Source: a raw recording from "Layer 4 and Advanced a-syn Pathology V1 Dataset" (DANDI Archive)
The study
Alpha-synuclein preformed fibrils, which seed Lewy-like aggregates, were injected into mouse primary visual cortex (V1), and neuronal calcium was imaged there in vivo months later. Control mice cannot be told apart in the files, so it is unknown whether this mouse got fibrils.

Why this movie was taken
It is one of many runs collected to follow layer 4 activity 3-6 months after injection. It is a spontaneous activity run, as opposed to the visual stimulation runs, in live Scnn1a-Cre:GCaMP8s mouse 1305 at 5 months. GCaMP8s, mainly in layer 4 excitatory neurons, brightens when they fire; it does not label aggregates. Left: two-photon fluorescence, fixed contrast. Right: same field, dF/F above each pixel's 30th percentile in this clip, black 0% to white +120%; fine speckle is noise and embossed edges are tissue motion. The clip is 59.6 s, 150 frames about 0.4 s apart, each averaging 4 raw frames (10 Hz), taken from the middle of a 3000-frame run, so very brief events are blurred. Frames were rigidly aligned (shifts up to 5 px) and smoothed; bleaching was not corrected. Scale and whether the mouse was awake are not given. The excerpt was not chosen for its content.

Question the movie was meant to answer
During a spontaneous run, which cells, if any, change in calcium signal, when, and are any changes isolated or shared across the field?

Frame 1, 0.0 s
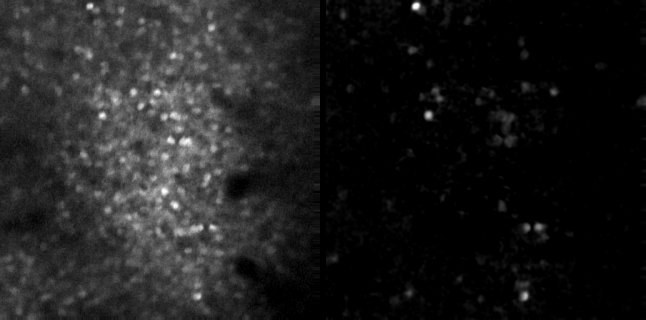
The tissue is living mouse V1, where layer 4 excitatory neurons, many of them small and tightly packed, receive visual drive from the thalamus, excite one another and pass activity mainly to layers 2/3, with local interneurons holding them in check. When a neuron spikes, calcium enters through voltage-gated channels, binds GCaMP8s and brightens the soma; the signal fades as calcium is cleared. Injected fibrils can template endogenous alpha-synuclein into aggregates, often affecting presynaptic terminals, so altered synaptic drive could change how often cells fire or how tightly they fire together. This run samples activity without a programmed stimulus, and neither aggregates nor treatment can be read from it.

The network is now sparsely active. GCaMP-expressing somata crowd the central tissue over a hazy glow, probably neuropil and out-of-focus cells, while the rounded dark gaps are probably blood vessels. In dF/F, only a few scattered somata stand well above their own baselines, including two close neighbours that are raised together. A weaker, blurrier rise spans a small central cluster, perhaps several cells with their neuropil. Most neurons sit near baseline, so no field-wide event is under way; a single frame cannot tell whether the raised cells have just fired or are decaying.

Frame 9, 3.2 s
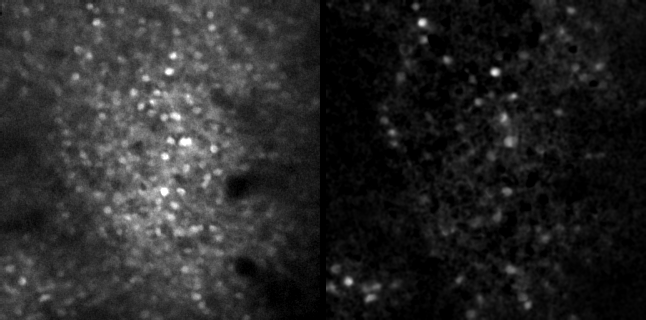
Activity is passing from one small set of layer 4 neurons to another, with no single wave recruiting the field. The cells raised at the start first strengthened together: the bright cell on the flank of the dense region and the two close neighbours all climbed to a shared peak near 0.8 s. They then faded, and all were near baseline by 2.8 s. GCaMP8s usually decays within a fraction of a second after a single spike, so signals held this long probably reflect continued firing.

Other neurons took over in turn. An adjoining pair rose by 1.6 s and had largely faded by 2.8 s, when a soma nearby and another farther out became strongly active; motion smears the field at 2.4 s, so the exact handover is hidden. By 3.2 s several neighbours in a peripheral patch had brightened within about 0.4 s, a locally shared rise that could come from common input or mutual excitation. A faint field-wide haze may be neuropil activity or slight focus drift; a similar one at 1.2 s did not last.

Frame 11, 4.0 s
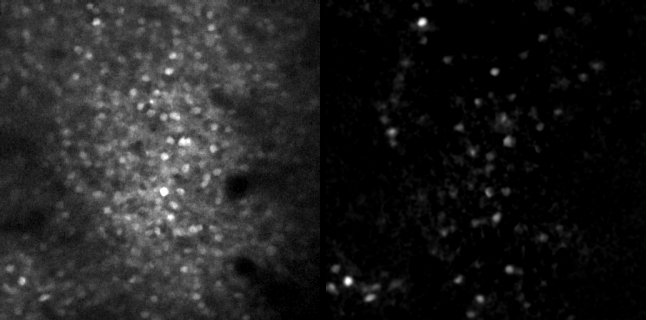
The shared background signal is subsiding while a few neurons stay active, so the faint field-wide rise at 3.2 s was brief and did not grow into a network event. The haze thins by 3.6 s and is nearly gone by 4.0 s. That fits a short pulse of neuropil activity, but a small focus shift recovering would look the same.

Individual cells are following their own time courses. The strongly active soma above the dense region loses over 40% of its signal within 0.8 s, as expected when firing slows and calcium is cleared, while the soma farther out stays bright. In the peripheral patch, the brightest neuron is still climbing against the falling haze, from about 75% to 110% dF/F, and its neighbours remain moderately raised. That local group is therefore probably still receiving drive or exciting itself.

Several central somata rise modestly, but separately. One is crescent-shaped beside a very bright cell, so it may be tissue motion instead of firing.

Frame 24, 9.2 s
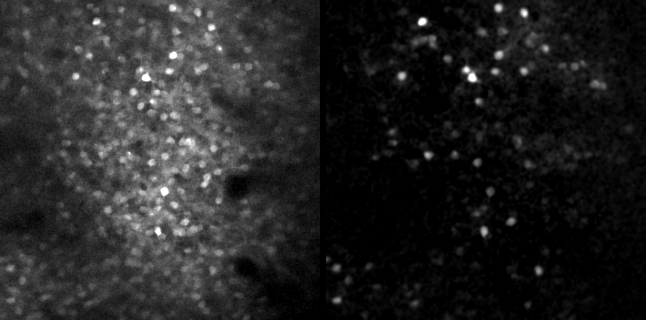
Activity has shifted from the peripheral patch to a loose set of neurons in and above the upper part of the dense region, and these cells stay active for seconds. Most of the patch falls to low signal by 5.6 s, though its brightest neuron fades more slowly until about 7 s, so whatever drive they shared was temporary. The soma above the dense region, declining at 4.0 s, reaches the top of the dF/F range again by 5.2 s, stays there to about 7.2 s and then fades, which suggests a second, sustained bout of firing.

Two touching neurons nearby rise together by 6.4 s, and one is brightest at 9.2 s. Several neighbours also hold intermediate signals from 6.4 s onward, while the far soma stays bright throughout. Such plateaus outlast GCaMP8s decay, so these cells probably keep firing under continuing input, though slow focus drift could also favour this region.

Onsets remain staggered: a soma low in the dense region joins only by 9.2 s. The mesh-like rise at 4.8 s was brief and probably motion. A faint haze on one flank from 8.4 s may be neuropil.

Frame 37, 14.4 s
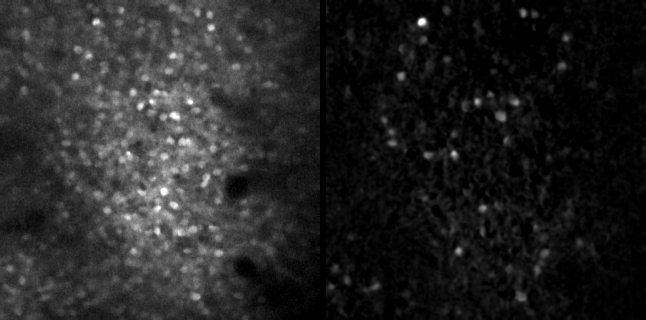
The upper group of neurons is winding down, and activity is passing to a small cluster just inside the dense region. The touching pair fades steadily from 9.2 s and is nearly at baseline by 12.8 s, while its neighbours drop out at different times. That slow, staggered loss fits cells receiving less drive and firing less often, since GCaMP8s alone would decay faster. The far soma stays bright throughout, so its firing is probably sustained independently of that group.

In the new cluster, one neuron is raised by 12.0 s. A nearby soma then brightens sharply between 12.8 and 13.6 s and loses much of its signal by 14.4 s, as expected of a short burst. Two close neighbours are raised as it fades, which could reflect shared input or local excitation.

The flank haze persists to about 10.8 s and then weakens, consistent with a diffuse neuropil signal. Embossed texture from 12.8 s indicates tissue motion, so weak central rises and the streaks around the bursting cell are uncertain.

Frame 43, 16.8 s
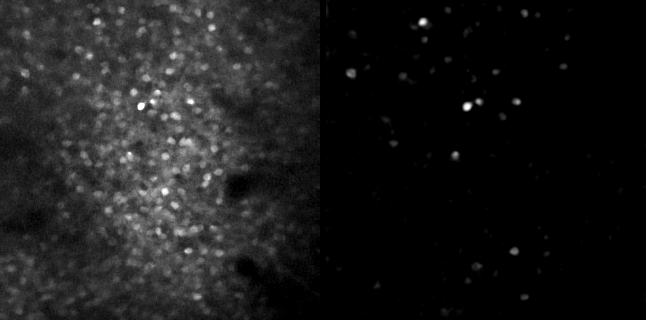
A group of upper neurons brightens and fades together, led by one cell's strong burst, while the lower network grows quieter. The bursting soma is only weakly raised at 15.2 s, brightens steeply by 15.6 s and stays near the top of the dF/F range through 16.8 s. It also becomes one of the brightest cells in raw fluorescence, so it is probably firing repeatedly.

Its touching neighbour and about nine other upper neurons, some already active and others nearly silent, rise by roughly 20-55 points of dF/F to 16.0 s, and most fall back by 16.8 s. No lower neuron rises comparably. This regional, synchronous rise fits a brief shared input to the upper cells; the widespread haze at 15.6 s could be neuropil, but recovery from a dimmer, possibly defocused moment at 15.2 s may add to it. The haze is gone by 16.4 s, and no field-wide recruitment follows.

Elsewhere, weakly active lower neurons fade at different times, while one low soma rises from 16.4 s and another on the far flank by 16.8 s. The far soma above the dense region remains active and takes part in the 16.0 s rise.

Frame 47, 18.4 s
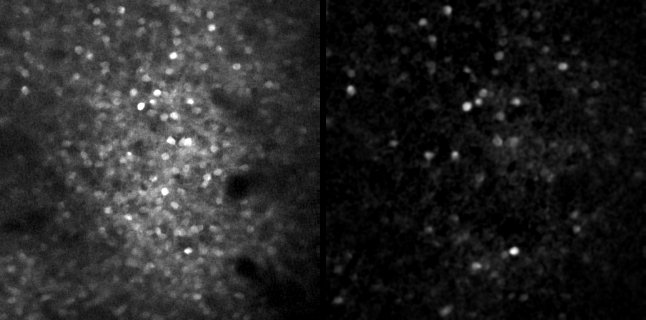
A weak shared rise is building across the network while individual neurons keep to their own timing. Diffuse signal appears in patches at 17.2 s and spreads over most of the field by 18.0 s. By 18.4 s it is strongest around two neighbouring central somata, which brighten together in both raw fluorescence and dF/F. That fits a local group receiving common input, with active neuropil around it. It builds for longer than the earlier brief hazes, but the mesh-like texture at 18.0 s indicates motion or a focus change, which could explain some of the widespread part.

The low soma that began rising at 16.4 s is strongly active by 17.2 s and stays so, and the bursting upper neuron fades only slightly, so both probably keep firing. The far soma, bright for many seconds, finally dims from 17.6 s. On the far flank, one neuron peaks at 17.2 s and fades as its close neighbour rises, so nearby cells need not fire together.

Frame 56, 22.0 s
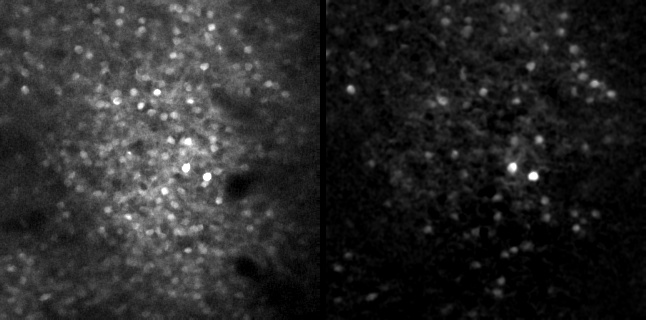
The weak shared rise crests at 18.8 s without becoming a network-wide event, then gives way to sustained firing in a few neurons. Around that crest, several scattered lower neurons brighten together, but most weaken by 19.6 s along with the haze, as expected of a brief common input; a small focus change could contribute. The low soma active since 17.2 s also fades, and the upper bursting neuron declines to weak signal. The diffuse background then climbs back from 20.0 s and by 22.0 s nearly matches the earlier crest, so a second weak shared rise is under way.

Locally, activity lasts longer. A soma beside the large dark vessel rises sharply by 18.8-19.2 s and stays bright to 22.0 s, so it is probably firing repeatedly. Diffuse signal persists beside it, and a second soma emerges there as a faint ring at 20.8 s, then becomes intense by 21.6 s. Its delayed onset fits local excitation or separately timed shared input.

Several neurons on the upper flank are raised together by 21.6 s, after one led at 20.0 s. Embossing at 21.6 s indicates motion, so some of this group's rise, and of the returning haze, may be a focus shift.

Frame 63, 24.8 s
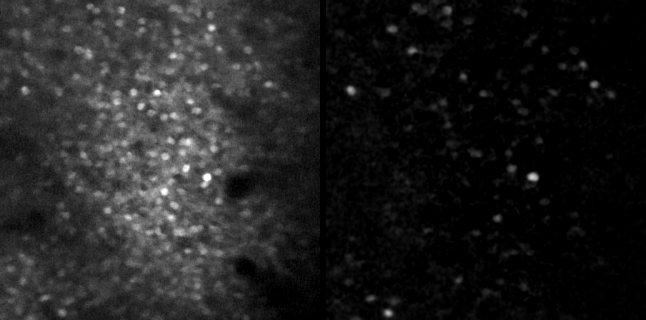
The pair of neurons beside the large vessel is uncoupling. The late-joining soma loses signal steadily from 22.4 s and is only weakly raised by 24.8 s, while the one closer to the vessel stays near the top of the range to 24.4 s and then drops by about a third. The diffuse signal around them also fades, so any drive they shared has probably weakened while one cell keeps firing. A decline over about 2 s suggests dwindling spikes, since calcium clearance alone should be faster.

Elsewhere, activity remains staggered. A soma above the center brightens by 22.4 s and then fades slowly. The upper-flank group thins out, though one member is strong again at 24.0 s. A neuron at the lower edge switches on between 23.2 and 24.0 s, and the far-flank soma stays bright throughout.

The weak shared rise does not last: background halves at 22.8 s, rebuilds to 24.4 s and drops abruptly at 24.8 s. Quieter neuropil would do this, but raw fluorescence also looks softer, so a focus shift may contribute.

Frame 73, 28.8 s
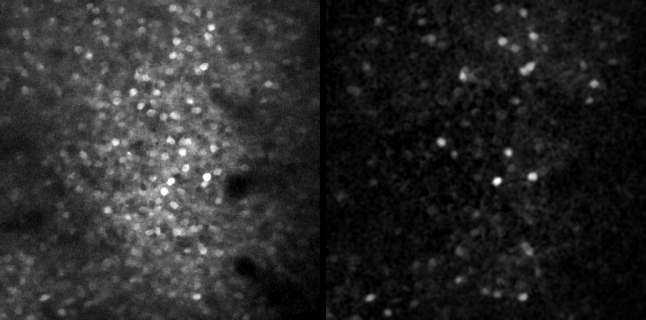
Activity is building again, as several separated neurons switch on one after another while the background stays low until near the end. A central soma is weakly raised at 25.6 s, climbs steeply by 26.0 s, and then stays near the top of the dF/F range through 28.8 s, so it is probably firing repeatedly. The vessel-side neuron, after a brief rebound at 26.0 s, dims to about 27.2 s and then recovers most of its signal by 28.8 s, suggesting slower firing followed by renewed drive, although motion at 26.8 s may deepen the dip. A lower soma stays active from 25.6 s, while the far-flank cell fades.

From 27.6 s recruitment widens: two more central somata rise at different times, and in the upper region one cell of a touching pair brightens by 28.0 s, with its partner strong by 28.8 s. Common input or local excitation could link that pair. A nearby wedge-shaped rise may combine a soma with its processes or neuropil. The haze returning at 28.8 s could be shared neuropil activity or a slight focus change.

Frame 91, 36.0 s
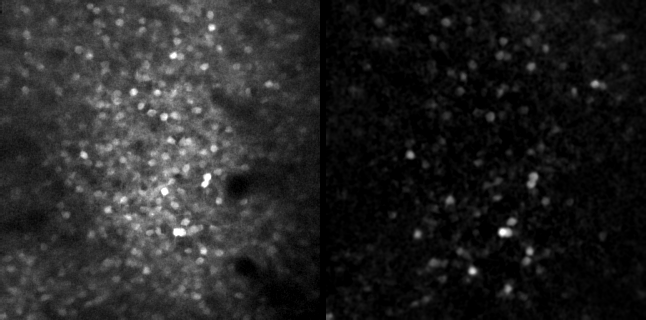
Activity is moving from the central and upper neurons into the lower dense region, where a local group is recruited over several seconds. Several lower neurons jump together at 29.2 s, one briefly reaching about 100% dF/F, then diverge. One of these peaks near 31.2 s, and the early leader returns to peak near 32.4 s. Another climbs slowly to 35.6 s and is declining by 36.0 s. Two touching somata strengthen in turn, one by 33.2 s and the other by 34.8 s, when both are intense; at 36.0 s the earlier one is dimmer while its partner stays bright. Shared input or mutual excitation could hold this pair active, but optical overlap may exaggerate their similarity.

The central somata active at 28.8 s fade at different rates, and the upper touching pair is losing signal by 33.6 s. An upper-flank soma outlasts them, near ceiling from about 31 to 33 s. The vessel-side neuron fades to weak signal around 32-34 s, then returns by 34.8 s, with an adjoining cell clearly raised by 36.0 s.

Haze builds sharply at 30.8-31.2 s to the strongest shared rise so far, densest over the lower recruited group, and stays high to about 35 s. Its regional emphasis fits neuropil drive, though focus drift could contribute; no field-wide burst accompanies it.

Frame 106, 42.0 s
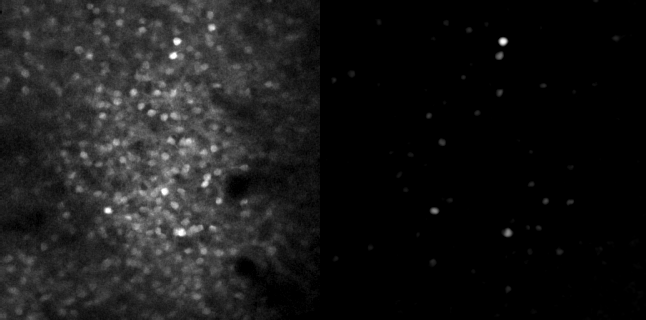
Lower-region activity is thinning and changing hands, while separate neurons switch on elsewhere. The vessel-side pair falls to weak signal by 39.2 s, and the lower soma that had climbed slowly also fades, so their drive has probably weakened. Within the lower touching pair, one cell dominates until 39.2 s, both are moderate at 40.0 s, and the partner takes over by 40.8 s. This handover shows that they are two neurons with separable firing, even if optical overlap blurs them.

A soma on the lower flank is inconspicuous at 38.0 s and intense by 39.2 s, even as the background falls. It drops to about half by 40.0 s and then holds that level to 41.6 s, which fits a sharp burst followed by slower, continued spiking. In the upper region, one neuron rises by 39.2 s; its close neighbour follows at 40.0 s and is strongest from 40.8 s, consistent with local excitation or staggered shared input.

The background, low at 40.0 s and partly recovered at 40.8 s, drops sharply by 42.0 s. Quieter neuropil or a focus shift could explain this, and either may exaggerate the weaker cells' fading.

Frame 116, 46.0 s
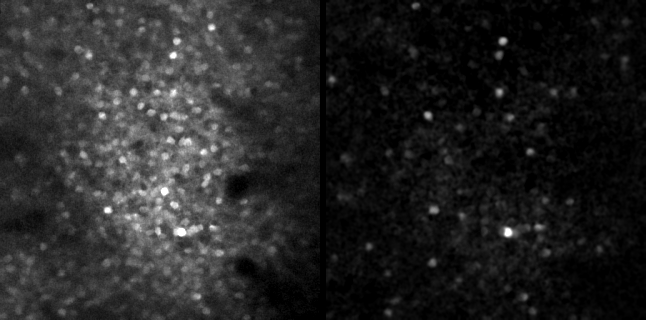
Most of the network remains sparsely active, with a few neurons holding moderate firing until one lower cell abruptly reactivates. The dominant soma of the lower touching pair weakens through 44.0-45.2 s, then becomes intense by 46.0 s in both raw fluorescence and dF/F. A rise within about 0.8 s fits a new burst of spikes. Its neighbours brighten far less, so any shared drive recruits them weakly.

In the upper pair, the leading neuron stays bright to 44.0 s and then dims gradually while its partner stays moderate, which suggests slowing firing in one cell. A central soma switches on by 42.8 s and keeps a plateau, probably through repeated spiking; another near the vessel peaks around 44.0 s and fades by 46.0 s.

The background drop at 42.0 s reverses by 42.8 s, so it was no lasting quieting. Mesh texture at 44.0 s indicates motion; the smoother haze at 46.0 s could be neuropil activity or a focus change.

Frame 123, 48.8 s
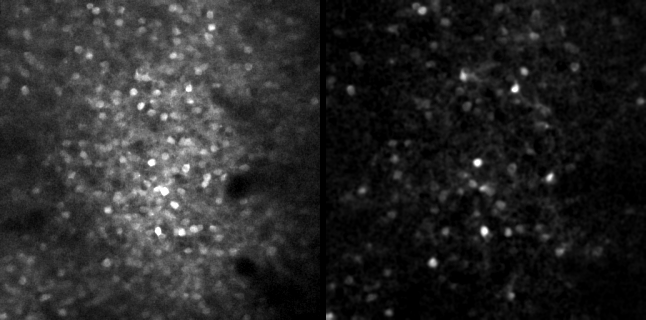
The network shifts from one dominant bursting neuron to a wider, staggered recruitment. The background falls sharply by 46.8 s, through quieter neuropil or a focus change, yet the lower cell that reactivated at 46.0 s stays intense. It then fades from 48.0 s while a nearby soma, weakly raised since 46.4 s, climbs until it dominates by 48.8 s. This gradual handover fits shared input or local excitation with different firing in each cell.

A central soma first appears at 47.2 s, is intense by 48.0 s and holds, so it is probably firing repeatedly. Several weaker cells below it rise over the same period, and a soma beside the large vessel brightens steadily. In the upper dense region, one neuron leads at 48.0 s and its neighbour overtakes it by 48.4-48.8 s, as the older upper pair fades.

The haze returns from 48.0 s, consistent with renewed shared drive, though refocusing could add to it. The sharp, separately timed somatic rises are harder to explain by focus alone.

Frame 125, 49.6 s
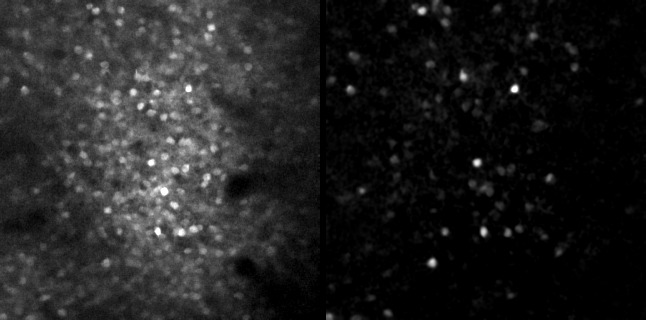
The wider recruitment is already receding, leaving a few neurons active on their own. The diffuse background falls stepwise through 49.2 and 49.6 s, and many weakly raised somata fade with it, as expected if a brief shared drive is ending. However, raw fluorescence also dims and mesh texture appears at 49.2 s, so motion or a focus shift may contribute. The haze from 48.0 s was therefore another short rise that did not grow into a network burst.

The brightest cells separate as it ends. The upper dense-region soma stays near the top of the dF/F range while a close neighbour fades, so it is probably still firing repeatedly. The central soma holds most of its signal. The soma beside the large vessel dims steadily, and the dominant lower soma weakens mainly by 49.6 s, which fits slowing spikes and calcium clearance. Several of the lower soma's neighbours keep moderate signals, so this row of cells is not simply following the background.

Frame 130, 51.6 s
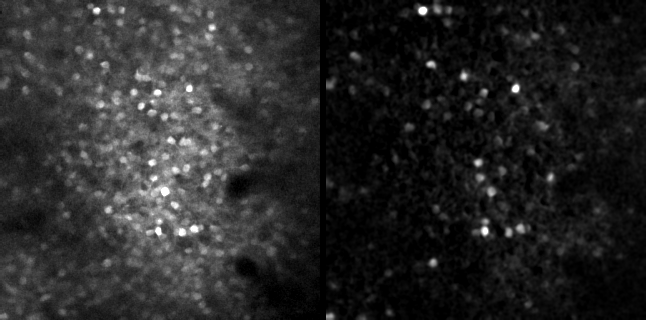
The network falls to a quiet low by 50.4 s and then begins another weak, widespread recruitment, while a few neurons fire through both phases. The diffuse background nearly vanishes at 50.4 s and builds stepwise to 51.6 s, most evidently on the vessel side. Shared neuropil drive could produce this, but the mesh texture suggests that motion or refocusing contributes.

The upper dense-region soma stays near the top of the dF/F range even at the low, and a soma at the field's upper edge strengthens through it, so both are probably firing repeatedly. In the lower row, the formerly dominant cell dims slightly and then re-brightens from 50.8 s as a neighbour strengthens, consistent with renewed local drive. The central soma dips, recovers by 51.2 s and is lower again at 51.6 s, so its firing continues unevenly.

Against this, an isolated lower soma fades. A neuron below the central one, persistently among the brightest in raw fluorescence, climbs from 50.8 s to about 80% dF/F by 51.6 s, another between them emerges by 51.6 s, and an upper soma switches on by 51.2 s. These staggered onsets argue against one synchronous event.

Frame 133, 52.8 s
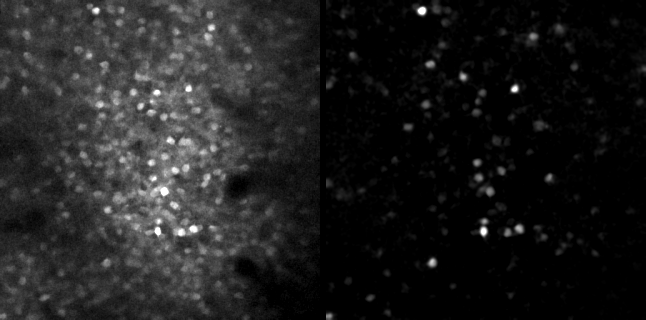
The weak shared rise crests by 52.0 s and collapses by 52.8 s, leaving sparse somatic activity on a very quiet background. The mesh texture fades with it, so motion or a focus change probably added to whatever neuropil drive was present. As with the earlier hazes, no network burst follows.

The most active neurons pass through this drop almost unchanged. The upper dense-region soma, the upper-edge soma and the dominant lower-row cell stay near the top of the dF/F range, so their signals do not depend on the background and probably reflect continued spiking. The isolated lower soma, fading earlier, has stopped declining and holds a clear signal.

Other cells follow the downturn. The lower central neuron peaks at 52.0 s and then dims over 0.8 s, as does the soma touching the dominant lower cell, which fits weakening drive. On the upper flank, by contrast, a blurry soma strengthens slightly as the haze clears, perhaps with separate input.

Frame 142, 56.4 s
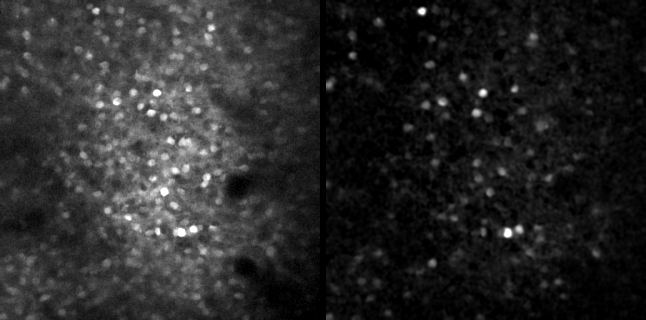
Activity is changing hands within both the lower row and the upper dense region. The formerly dominant lower-row cell fades steadily from 53.6 s to weak signal, while two adjoining cells farther along the row take over. One of them strengthens by 54.4 s. Its partner brightens by 55.2 s and is intense at 56.0-56.4 s in both raw fluorescence and dF/F, as the first dims slightly. This staggered relay fits local excitation or shared input reaching cells with different firing, and local inhibition might help quiet the earlier cell.

Above, the long-active dense-region soma also declines over about 3 s, so its spiking is probably slowing. Two nearby neurons become strong by 56.0 s and another by 56.4 s, while two more are raised only briefly around 55.2 s. The upper-edge soma stays bright throughout.

The background rises weakly at 54.0-54.4 s, falls by 55.2 s and returns by 56.4 s. Neuropil activity or motion could explain this, but the opposing somatic changes show no network-wide burst.

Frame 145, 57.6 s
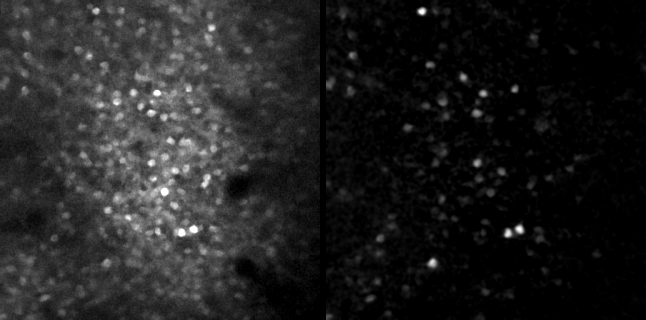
Firing is rebalancing between the two adjoining lower-row neurons as the rest of the network quiets. The cell that was intense at 56.4 s weakens gradually, while its neighbour, which had dimmed slightly, strengthens by 56.8 s and is the brighter of the two by 57.2-57.6 s. Their lead has now switched back within about a second, so the earlier relay was not a one-way spread along the row. Shared input with different spiking in each cell, or mutual excitation, could produce this.

Separately, an isolated lower soma holds a moderate signal until 57.2 s and then brightens sharply by 57.6 s as the background falls, which fits a new burst and argues against a field-wide focus change as its cause. The upper dense-region neurons decline together, while a soma just above them peaks around 56.8-57.2 s. The upper-edge soma stays bright.

The haze is nearly gone by 57.6 s, most clearly on the vessel side, through quieter neuropil or motion settling after the mesh texture at 56.8 s.

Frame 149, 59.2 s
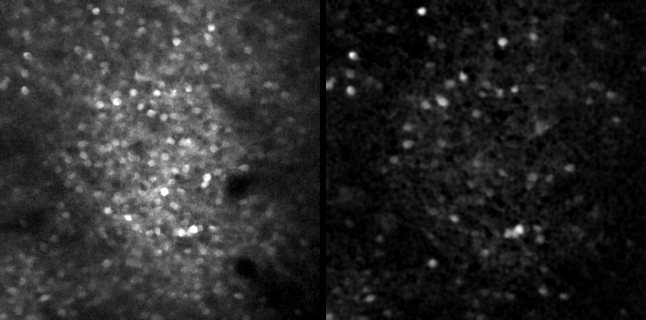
A new set of neurons is being recruited in the upper network as the central and lower cells quiet. Just inside the upper dense region, one soma strengthens from 58.0 s and is intense by 58.8 s. Another above the region first appears at 58.4 s and is strong by 58.8 s in both raw fluorescence and dF/F, which fits new spike bursts. Several neurons on the outer upper flank also strengthen, one mainly at 59.2 s, perhaps through shared input.

Meanwhile, central somata fade and the isolated lower soma's burst decays after 58.0 s. In the lower row, one neuron dims steadily while its partner remains bright, so their firing separates again. The upper-edge soma stays active throughout.

Haze returns from 58.8 s and spreads by 59.2 s. Neuropil drive or refocusing could explain it, but the opposing somatic changes cannot come from a uniform rise. The sampled activity thus remains mostly sparse and staggered, with local groups and weak shared rises but no clear network-wide burst.

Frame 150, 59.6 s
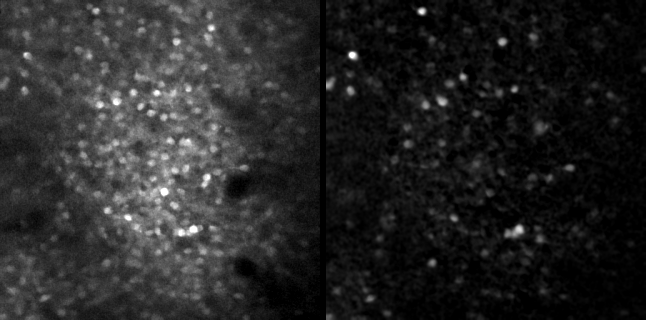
The weak shared rise that returned at 58.8 s is already receding, again without becoming a network burst. The diffuse background falls across the field by 59.6 s, and many modestly raised somata dim with it, as expected if neuropil drive eases. Raw fluorescence is also slightly dimmer, so a focus shift could contribute.

The strongest neurons lose much less. The upper-edge soma and the bright lower-row cell keep strong signals, probably through continued spiking. On the outer upper flank, one cell is still strengthening, to about 120% dF/F, while a close neighbour dims, so that group's rise at 59.2 s was not one shared time course. The recently recruited upper neurons weaken only slightly, which is too little over one frame to show that their bursts have ended. Near the large vessel, one soma holds its signal while a neighbour fades.

Overall, this minute shows mostly sparse, staggered firing, with locally shared episodes and brief, ambiguous field-wide rises. It cannot show whether alpha-synuclein pathology shaped that pattern.

